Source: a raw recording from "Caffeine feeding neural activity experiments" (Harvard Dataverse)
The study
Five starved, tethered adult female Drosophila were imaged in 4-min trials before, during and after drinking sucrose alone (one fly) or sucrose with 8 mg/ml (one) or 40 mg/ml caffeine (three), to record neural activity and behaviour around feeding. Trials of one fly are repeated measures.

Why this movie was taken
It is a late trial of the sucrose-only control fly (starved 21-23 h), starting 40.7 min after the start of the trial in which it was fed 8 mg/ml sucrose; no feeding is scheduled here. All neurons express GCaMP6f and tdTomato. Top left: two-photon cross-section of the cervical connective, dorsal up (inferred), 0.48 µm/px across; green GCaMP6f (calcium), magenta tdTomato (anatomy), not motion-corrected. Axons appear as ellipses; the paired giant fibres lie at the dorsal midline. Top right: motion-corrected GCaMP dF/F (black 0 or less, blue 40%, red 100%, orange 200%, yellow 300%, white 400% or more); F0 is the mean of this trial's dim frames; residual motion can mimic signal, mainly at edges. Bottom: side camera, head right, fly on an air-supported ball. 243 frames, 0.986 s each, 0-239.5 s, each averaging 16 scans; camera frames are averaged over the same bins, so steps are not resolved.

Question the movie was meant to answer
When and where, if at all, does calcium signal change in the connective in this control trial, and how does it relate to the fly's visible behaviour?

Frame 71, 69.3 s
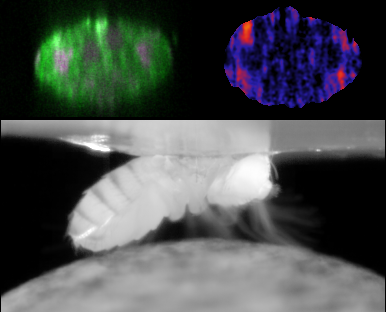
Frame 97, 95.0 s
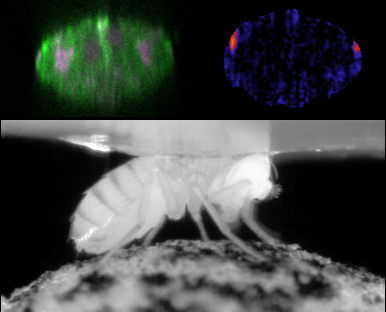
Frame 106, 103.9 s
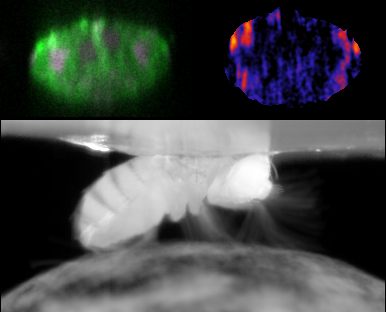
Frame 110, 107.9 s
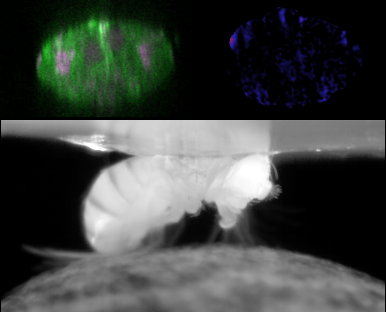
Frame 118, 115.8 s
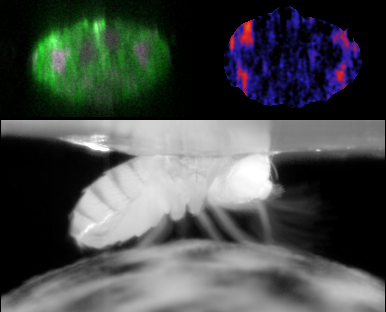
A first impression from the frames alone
Two adjacent dorsal axon groups exchange activity with motor state. Seen: the profile beside the midline is the bright one at 108.9, 129.6, 143.5, 153.4, 177.2, 191.0 and 197.9 s, mostly in the hindleg state. The midline profile is the bright one at 54.4, 61.4, 203.9, 204.9 and, weakly, 232.6 s, in standing or other movement. The exchange is also visible in raw GCaMP, where the lateral one is distinct at 129.6 s and the midline one at 204.9 s, with the connective nearly in place. At 30.7 s both are raised. Inference: two axon types with different, partly opposed, command or body-state signals lie next to each other. Opposed signals would suggest competition between motor programmes.

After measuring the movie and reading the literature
Neighbouring fly neck axons differ across movements
In one recording from one fly's neck, two neighbouring bundles of nerve fibres brightened in different behaviours, one mostly while the abdomen was curled down and the other during some other movements, but there is no evidence that they oppose each other and the full pattern did not hold up in the other recordings.

What failed comes first. The full pattern held in 0 of the 4 other movies opened, and identity, inhibition and cause are untested.

The cervical connective carries descending and ascending axons between brain and nerve cord. The first reader saw two neighbouring dorsal profiles trade brightness as this sucrose-fed control fly changed behaviour, and suggested competing motor programmes.

In this trial the state dependence is visible. The profile beside the midline (L) and the midline profile (M) are separate in both colours. L is high in 54 of 67 well-registered frames with the abdomen curled down, against 26 of 67 in other movement and 2 of 20 when still. M is high in 4 of 67, 28 of 67 and 2 of 20. Mean L is 1.74 times rest in flexion against 1.40 in other movement; M is 1.02 against 1.23. Pairs matched for displacement agree: L 1.74 versus 1.36, M 1.02 versus 1.20. The L-minus-M contrast passes a circular-shift test (p=0.005, the floor).

The controls are not clean. tdTomato shifts in the same direction, about a quarter as much. In the longest flexion runs L's tdTomato rises in the same 5 of 6 as its GCaMP, and M's falls in 6 of 6. M's fall as a ratio reaches only p=0.051. Blur during movement, or bleed-through between channels, therefore adds something, though L's GCaMP peak doubles from rest to flexion while its tdTomato peak barely changes.

Opposition is not supported. M in flexion is at rest level, not below it. Both profiles are high in 13 of 67 other-movement frames and correlate positively there. The overall raw correlation is modest (-0.24), near zero as a ratio, and deepens only after a shared signal is removed. The simplest reading is different but overlapping tuning.

Elsewhere the case weakens. In the same fly 21 minutes earlier L brightens in the single flexion run, but dividing by tdTomato gives about 1.37 versus 1.40 in other movement. In a different, unfed fly the figure is about 1.23 versus 1.23, a neighbouring profile does fall, and the two correlate positively. Two movies could not test it.

The passages read in the source paper do not describe this. The nearest opened paper, a descending-axon survey, reports position-dependent tuning and walking axons that also encode posterior movement. What remains new is one trial's contrast between two neighbours. Dorsal moonwalker ascending axons, linked to limb pushdown, are one candidate identity, untested. One-second averaging hides fast alternation and single axons. The next test is classified posterior movement in full-rate, non-rigidly registered data from all five flies.

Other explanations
1. Motion, local deformation, focus or channel bleed-through. For: tdTomato L-M shifts the same way (+0.12, p=0.005); the L tdTomato peak is 0.26 at rest, 0.27 flexed but about 0.225 in other movement, so blur lowers L in the comparison state; in the same-fly repeat normalisation removes L's preference. Against: L GCaMP peak 0.34 to 0.71 from rest to flexed with tdTomato nearly unchanged; matched frames. Sole cause about 12%; contributor very likely.

2. Reciprocal inhibition or programme competition. For: negative raw and partial correlations; both high in only 1 of 67 flexed frames. Against: M not below rest, co-activation, positive correlation in other movement, +0.35 in another fly, no perturbation. About 5%.

3. L follows the proboscis rather than abdomen/hindleg. For: proboscis often out in flexed frames. Against: standardised weights in the L ratio model are proboscis -0.25, abdomen +0.41, ball +0.36 (R2 0.43). The proboscis feature is crude and crossed by legs. About 8%.

4. L reports posture. For: lag near zero. Against: L low when flexed but still in the other fly (11 frames). An ascending movement report stays open.

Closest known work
Nearest: PMC9605690 (opened, passages), descending population imaging in the connective. Same: behaviour tuning by axon position, walk-encoding axons spread through the dorsal connective, rest-encoding ones medially near the giant fibres; walk-encoding DNs also encoded posterior movements, which resembles L. Differs: no DN best explained posterior movements (rare there); DN-only labelling. Left as new: only that two neighbouring dorsal profiles differ in this way in one trial.

PMC6197219 (opened, passages): the dorsal moonwalker ascending pair (dMANs), imaged in the connective, correlates with limb pushdown. A candidate identity for either profile, untested.

PMC10076225 (opened, passages): ascending neurons encode walking, rest, grooming, proboscis extension; abdominal grooming and hindleg rubbing classified but rare.

PMC11186778 (opened, passages): DN clusters for different actions mutually inhibit in the connectome; DNg14 drives an abdomen dip, oviDN downward abdomen curling. Not these axons.

PMC4136539 (abstract only): suppression hierarchy among grooming programmes, behavioural.

PMC9411199 (opened, passages): source protocol.

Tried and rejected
Artefact checks: no repeated frames (minimum frame difference 2.4), red equals blue so green carries GCaMP alone in the display, 0.06% of green pixels at or above 250. Displacement as sole cause was rejected by matched frames. Reciprocal inhibition was rejected as the default because M stays at rest level and the sign flips in other movement. A possible contralateral partner of L at x about 108 in the dF/F panel (correlation with L +0.46, with M +0.15) was noted, not established. The feeding-trial abdomen map was discarded, as needle and lowered ball confound the feature.

Averaging and excerpting: each frame averages 16 scans and 3x3 pixels, so fast alternation, single axons and motion within a frame are hidden, and averaging motion can blur L in moving frames. It cannot by itself make L's GCaMP double with steady tdTomato over 5-33 s runs. dF/F clips negatives, so it cannot show suppression. The first reader's 12 frames were selected; all good frames are counted here.

Not run: bleed-through control, non-rigid registration, blind regions, hindleg-only regression, full-rate data, electron-microscopy matching. My first draft called the same-fly repeat clear; dividing by tdTomato shows it is not.

